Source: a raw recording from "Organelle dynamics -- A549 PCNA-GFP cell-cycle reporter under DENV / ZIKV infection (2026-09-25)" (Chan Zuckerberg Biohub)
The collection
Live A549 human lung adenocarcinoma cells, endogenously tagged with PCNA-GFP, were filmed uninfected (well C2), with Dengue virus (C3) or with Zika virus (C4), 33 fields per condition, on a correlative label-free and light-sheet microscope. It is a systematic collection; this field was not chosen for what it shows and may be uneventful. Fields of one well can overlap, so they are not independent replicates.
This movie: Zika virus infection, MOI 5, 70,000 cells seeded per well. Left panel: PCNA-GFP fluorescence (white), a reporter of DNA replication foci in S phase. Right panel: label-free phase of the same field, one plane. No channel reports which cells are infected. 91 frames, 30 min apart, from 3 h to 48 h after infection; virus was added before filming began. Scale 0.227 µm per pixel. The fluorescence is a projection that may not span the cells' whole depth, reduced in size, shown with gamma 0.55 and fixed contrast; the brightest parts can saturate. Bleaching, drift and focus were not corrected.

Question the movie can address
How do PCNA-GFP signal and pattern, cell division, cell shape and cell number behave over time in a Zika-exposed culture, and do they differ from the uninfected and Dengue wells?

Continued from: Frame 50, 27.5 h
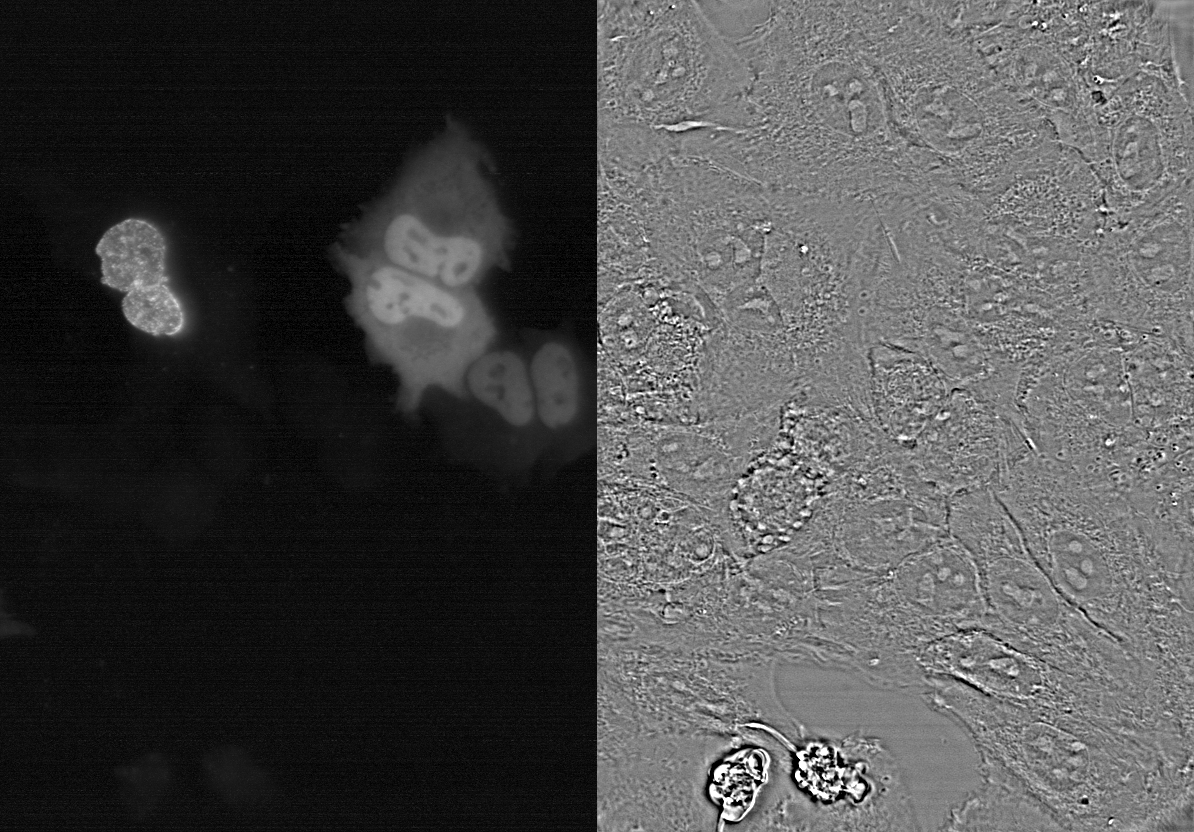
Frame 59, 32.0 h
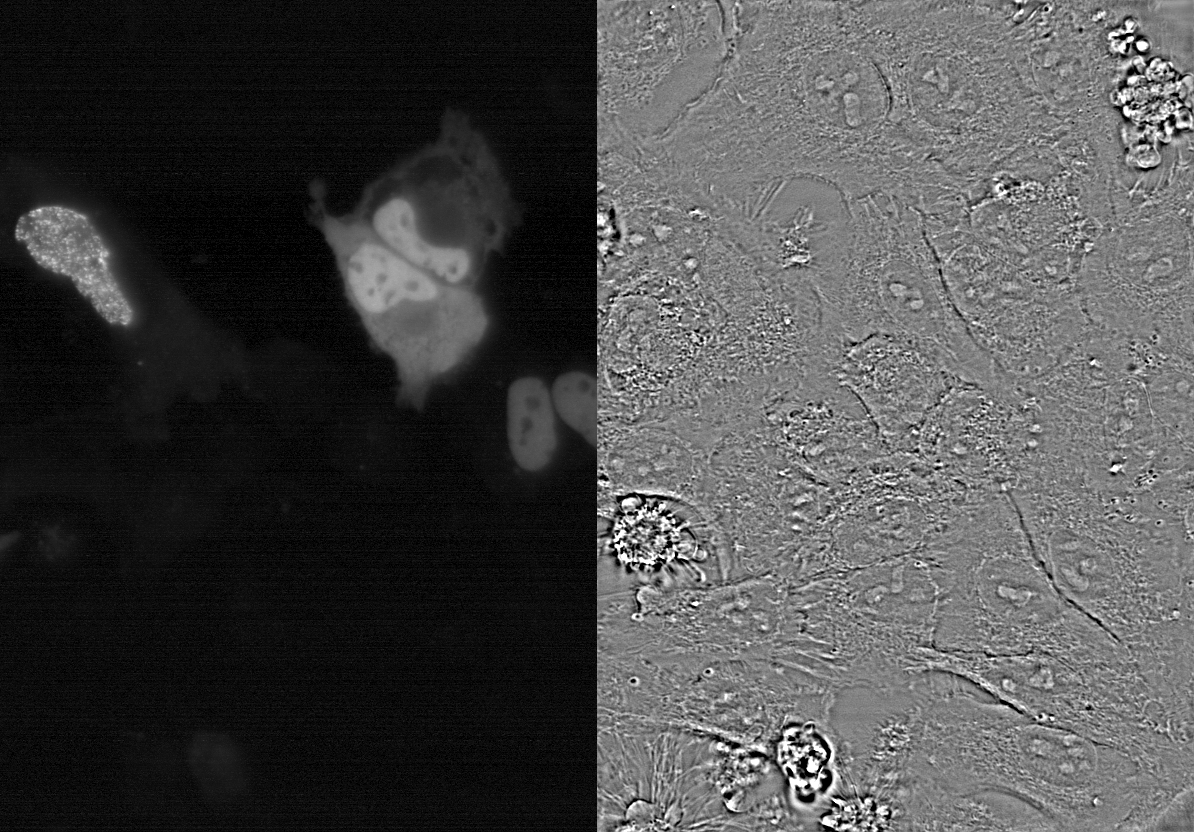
One brightly tagged daughter from the 24 h mitoses is reorganising its cytoplasm: its nucleus wraps around a PCNA-poor zone that grows darker and more sharply bounded by 32 h. Her cytoplasm in and around the zone is granular in phase, so a mass of vesicles or expanded membranes that crowds out cytosolic PCNA fits better than one clear vacuole or a compact Golgi–centrosome area. In other work Zika can remodel ER and vacuolate cells, but nothing marks virus here. The sister's nucleus broadens and its zone stays less distinct. All four daughters lack foci about 7.5 h after division, near the upper end of the earlier G1 range, so arrest cannot be claimed.

The second lobed nucleus still replicates, 18 h after it began, with many discrete PCNA foci at 32 h. Its neck widens and its lobes join into one tapered nucleus, suggesting they were continuous.

Cell loss is probably rising: a fragmenting, blebbed cell enters at the far corner by 30 h, and the bodies beside the gap break up. A faintly tagged, knobbly round cell at the opposite edge by 32 h could be dying or mitotic.

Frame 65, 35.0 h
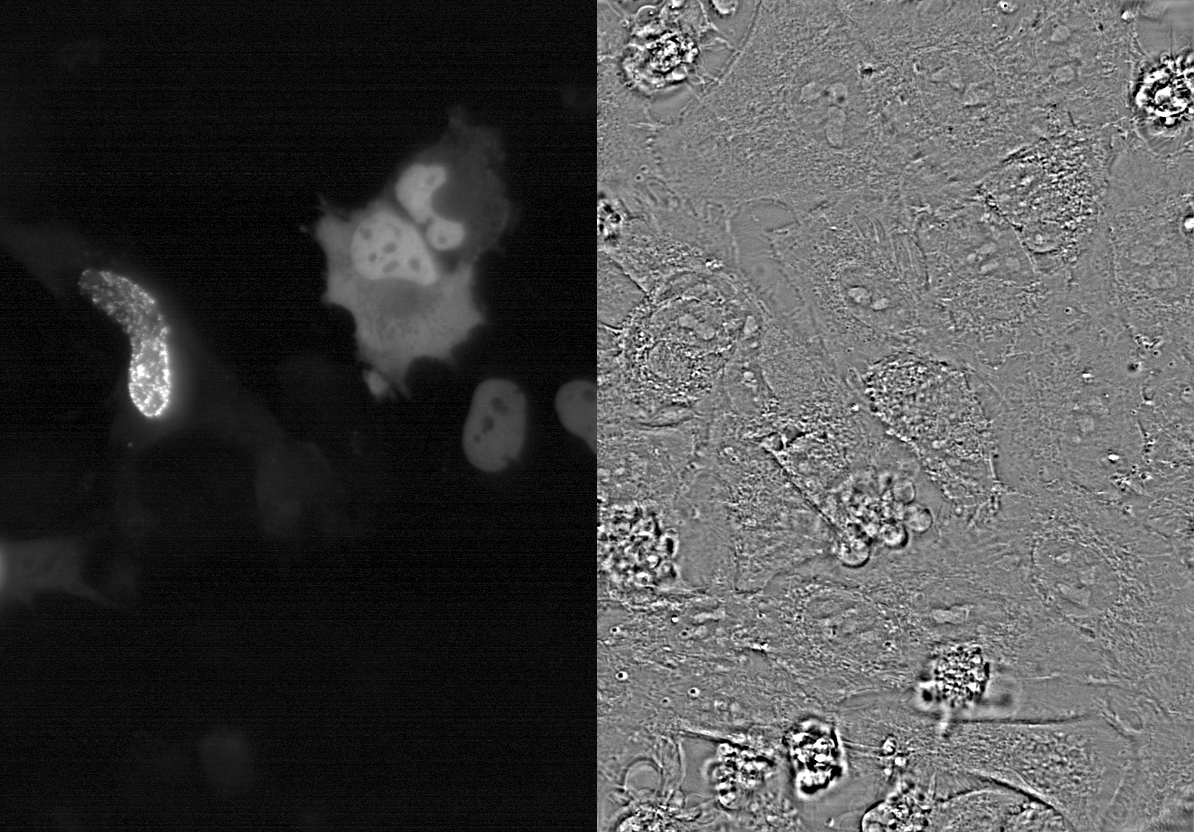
Cell death is now clearly spreading, while replication continues in one tagged cell. A cluster of blebs appears among granular cells by 33 h and persists, either a cell collapsing in place or a corpse settling there. Another cell contracts into a blebbed mass at 34.5 h and a compact body by 35 h. The knobbly edge cell stays round for at least 3 h, making death likelier than normal mitosis. Zika cytotoxicity is plausible, but infection is unmarked and crowding or culture stress could contribute.

The second lobed nucleus progresses toward later S phase: PCNA gathers into brighter rim foci and clusters, consistent with replication of peripheral heterochromatin. Focal since 14 h, it has been in S phase for about 21 h, twice as long as the two sisters that divided at 24 h, so its replication is slowed though not stopped. The nucleus also elongates and shifts its bulk from one lobe to the other, probably squeezed as the cell moves.

The indented daughter's nucleus tightens into two lobes joined by a narrow neck, as if the PCNA-poor compartment, granular in phase by 34 h, is pushing it. All four daughters remain focus-free about 10.5 h after division, longer than the earlier sisters' G1; delay or arrest is possible.

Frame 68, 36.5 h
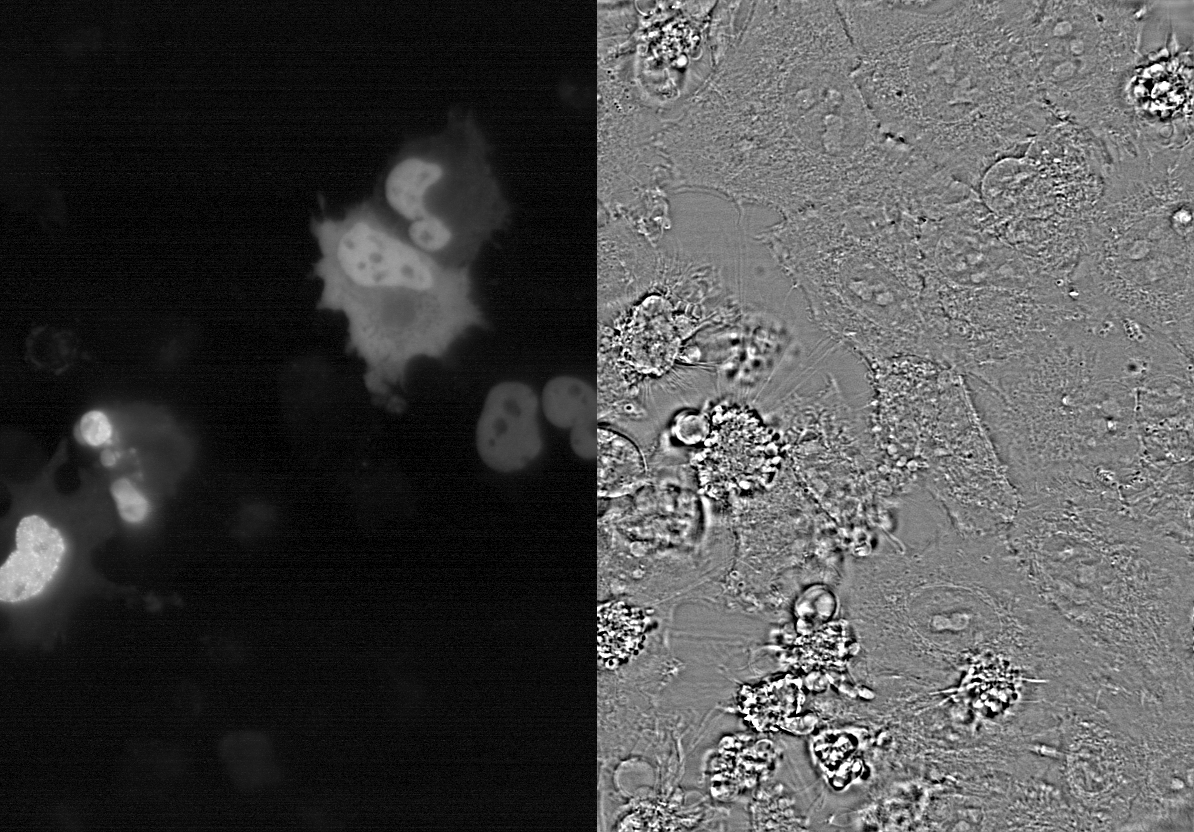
The tagged cell that has been replicating since 14 h now appears to die in S phase, without finishing replication or entering a recognisable mitosis. Its nucleus still carries many PCNA foci at 36 h, 22 h after they appeared; by 36.5 h the cell has contracted into a blebbed, granular mass, and its PCNA lies in two large compact bodies plus smaller fragments. This abrupt break-up fits apoptosis, with caspases dismantling the nucleus and myosin contraction driving blebbing. Catastrophic mitosis is less likely, given foci only 30 min earlier. Replication stress could link the long S phase to the death, but that is a guess.

Death and detachment spread around it: more blebbed cells gather near the former gap, and the granular neighbour rounds on retraction fibres, leaving bare substrate. This strengthens the case for cytotoxicity, but a dying neighbour need not be infected.

Replication has not stopped everywhere: a cell entering from the edge has a nucleus filled with fine PCNA foci. The four daughters stay smooth about 12 h after division, making G1 delay or arrest more plausible; the indented one still holds its constricted nucleus.

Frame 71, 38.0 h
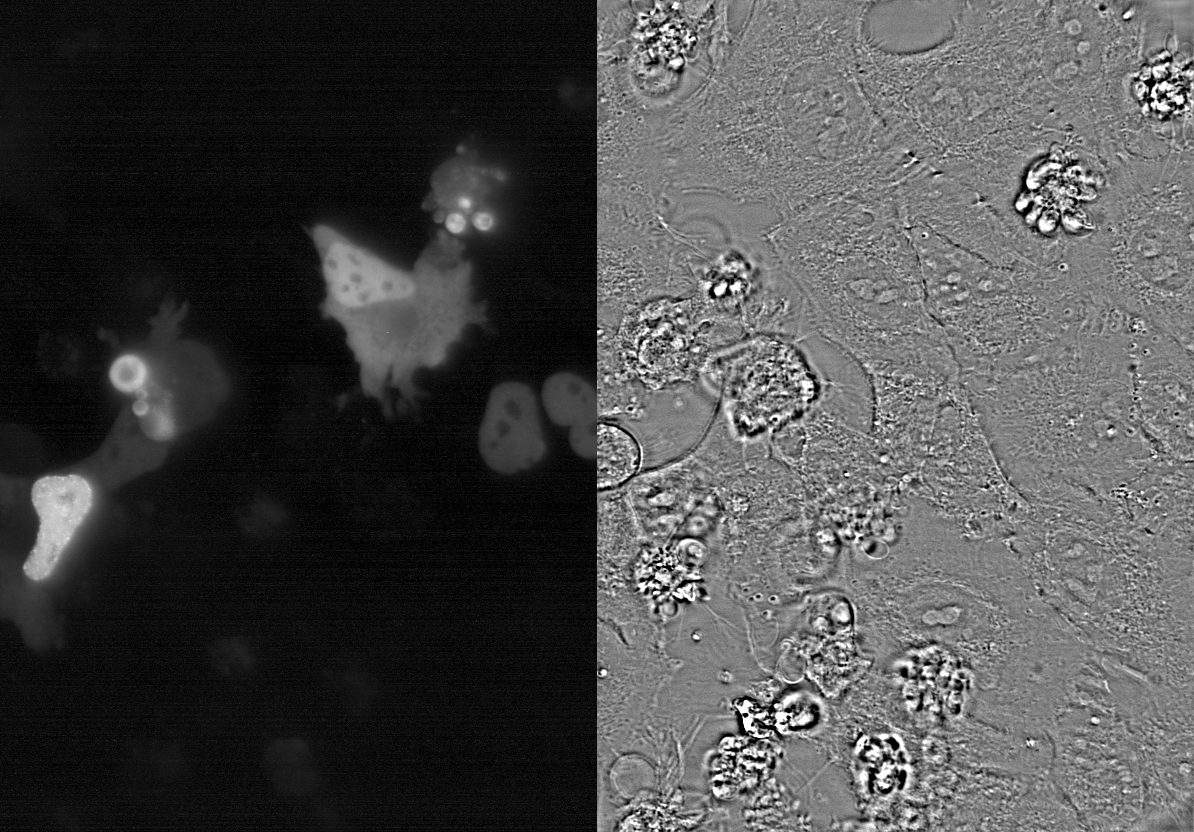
The daughter with the indented nucleus now dies. Its two-lobed nucleus shrinks and scallops around the PCNA-poor compartment by 37 h, then breaks into round PCNA bodies by 37.5–38 h as the cell pulls off its neighbours into a compact, blebbed mass. Nuclear fragmentation with blebbing fits apoptosis. It had no foci, so death is not confined to S phase. Its PCNA-poor zone preceded death by roughly 10 h; Zika-induced vacuolation and death are known elsewhere (PMC9555206), but a causal link here is a guess, and her sister has carried a fainter zone of the same age without dying.

The sister keeps an intact, smooth nucleus. The three surviving daughters lack foci about 13.5 h after division, so G1 delay or arrest gains support.

In the earlier S-phase corpse, one nuclear fragment becomes a PCNA shell around a dark core, another fades, and the blebs give way to a smoother, swollen body, perhaps secondary necrosis. The cell beside it still replicates, with fine but fainter foci, and extends toward the corpse, so its motility persists.

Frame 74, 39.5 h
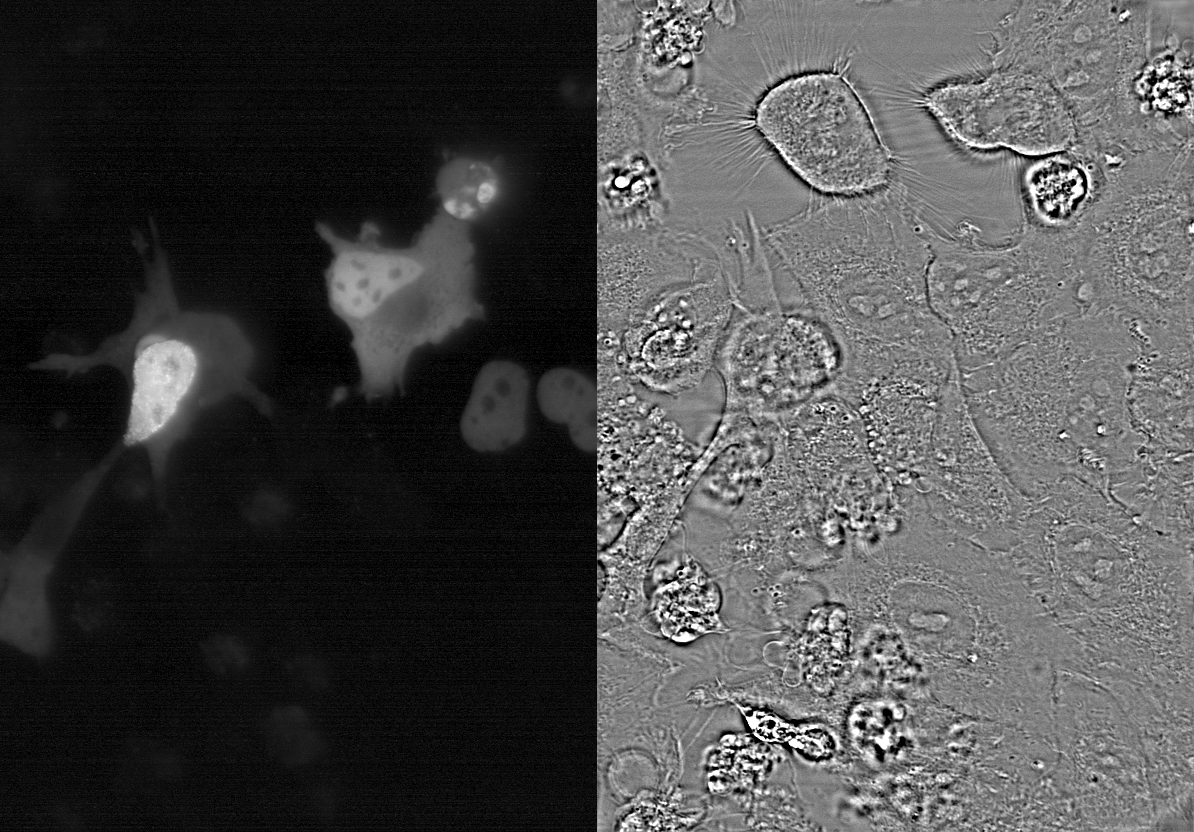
The replicating tagged cell migrates onto the S-phase corpse without an abrupt stop to DNA synthesis. Its protrusions lead past the dead body, and its nucleus then follows, squeezed long and tapered at 39 h and rounder in front by 39.5 h, leaving a thin trailing process. Actomyosin and nucleus–cytoskeleton links probably move the nucleus in this way. Fine PCNA foci persist but are weaker than at 36.5 h, so replication may be winding down. The nucleus covers most of the corpse's PCNA bodies in projection, which does not show engulfment.

Elsewhere, two flat, untagged neighbours abruptly retract between 39 and 39.5 h, leaving bare substrate and dense retraction fibres. Contractility is probably winning over adhesion. Mitotic rounding is possible, but both retracting together without visible chromosome plates makes a shared loss of adhesion, perhaps before death, equally plausible.

The dead daughter compacts into a rounder body with regrouped PCNA clumps, still touching its intact sister. The three surviving daughters remain smooth about 15 h after division, further supporting G1 delay or arrest.

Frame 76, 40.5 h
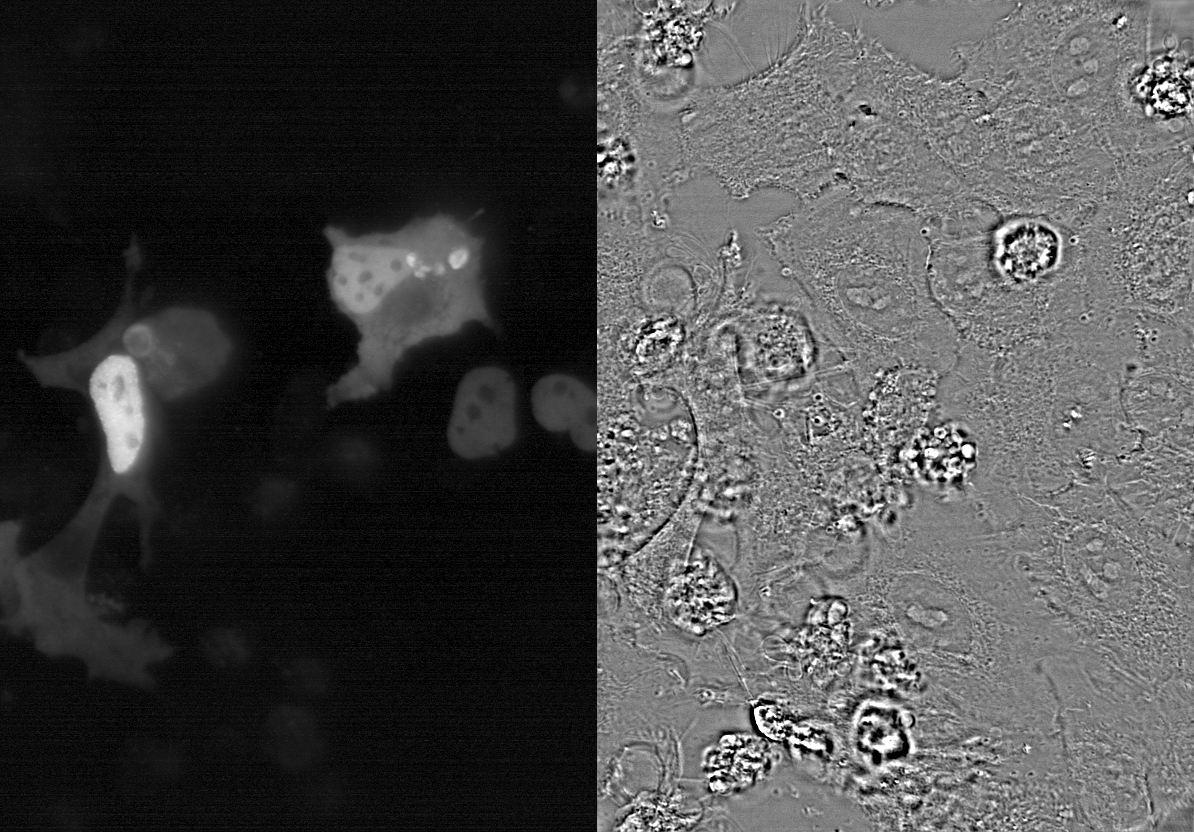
The two untagged cells that retracted at 39.5 h recover, which argues against my suggestion that they were losing adhesion before death. One is already spreading at 40 h, and by 40.5 h both are flat, their retraction fibres gone and the bare substrate largely re-covered. With no daughters resolved, transient contraction followed by renewed actin-driven protrusion fits better than mitosis.

The replicating cell's nucleus moves back off the S-phase corpse as a broad lamella opens at its rear end, suggesting a reversal of polarity. The corpse's PCNA shell re-emerges intact, so the contact was overlap, not lasting engulfment. Weak PCNA foci remain at 40 h; by 40.5 h the nucleus is nearly uniform, as when clamps unload. No coarse late-S foci came first, so whether the whole genome was copied is uncertain.

The dead daughter's PCNA fragments now lie within the outline of its surviving sister, close to her nucleus. Epithelial cells can engulf apoptotic neighbours, but the corpse stays round and refractile, so it may simply rest on top. A granular body arriving by 40 h shifts by 40.5 h, probably a loose corpse.

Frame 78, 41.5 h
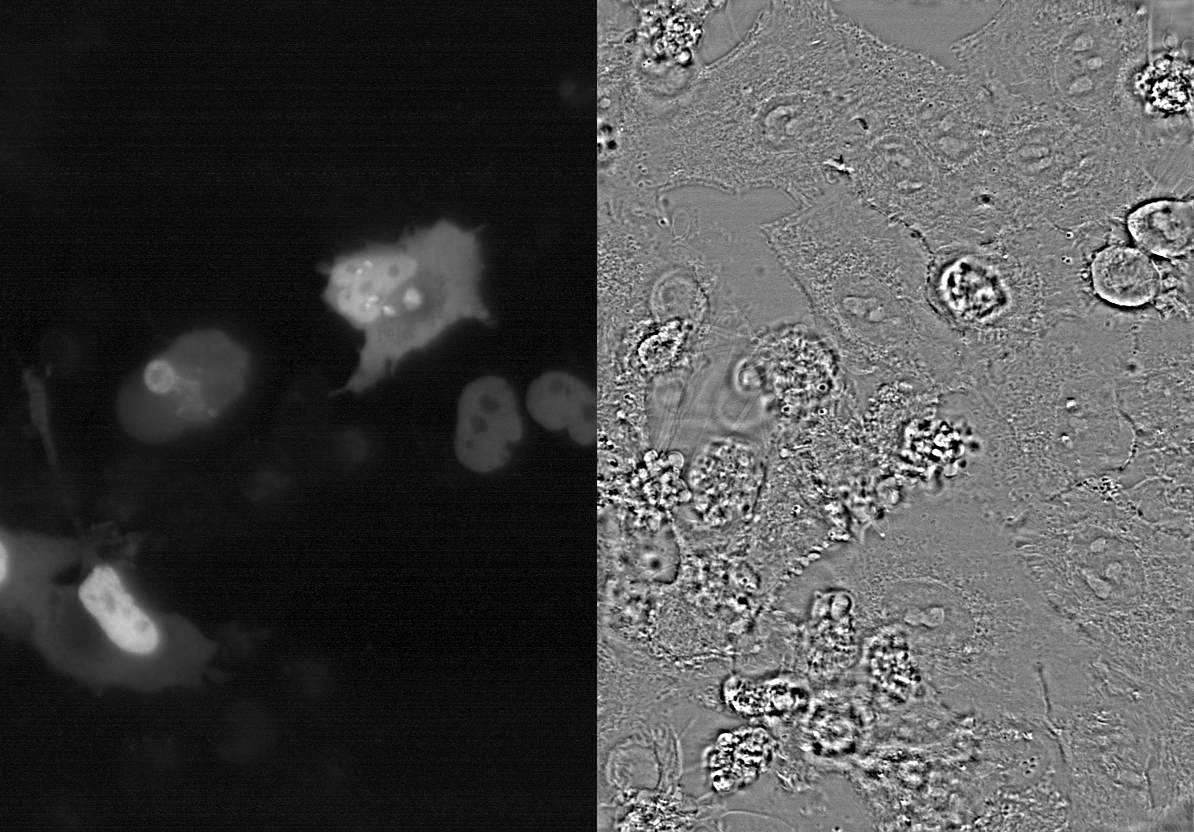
The culture can still divide at 41.5 h despite the deaths. An untagged cell that was flat at 40.5 h rounds on retraction fibres by 41 h and is replaced by two smooth, touching round cells by 41.5 h. This most likely marks cytokinesis, although no chromosome plates are resolved.

The migrating cell completes its reversal. Its nucleus moves off the S-phase corpse into the new lamella, leaving a long, thinning tail, probably because rear contraction and cytoskeletal pulling outpace release of the old adhesions. Its PCNA is now smooth around nucleolar gaps, as in focus-free nuclei, so active replication has probably ended, whether completed or aborted.

The dead daughter's PCNA fragments now overlie her sister's nucleus, and the refractile corpse shifts with them. Engulfment with inward transport or carriage on the cell surface both fit; these spots should not be read as new replication foci. The other two daughters stay smooth about 17 h after division.

At the edge, a large, rounded granular cell gives way to blebbed bodies by 41.5 h, probably collapse, cause unknown.

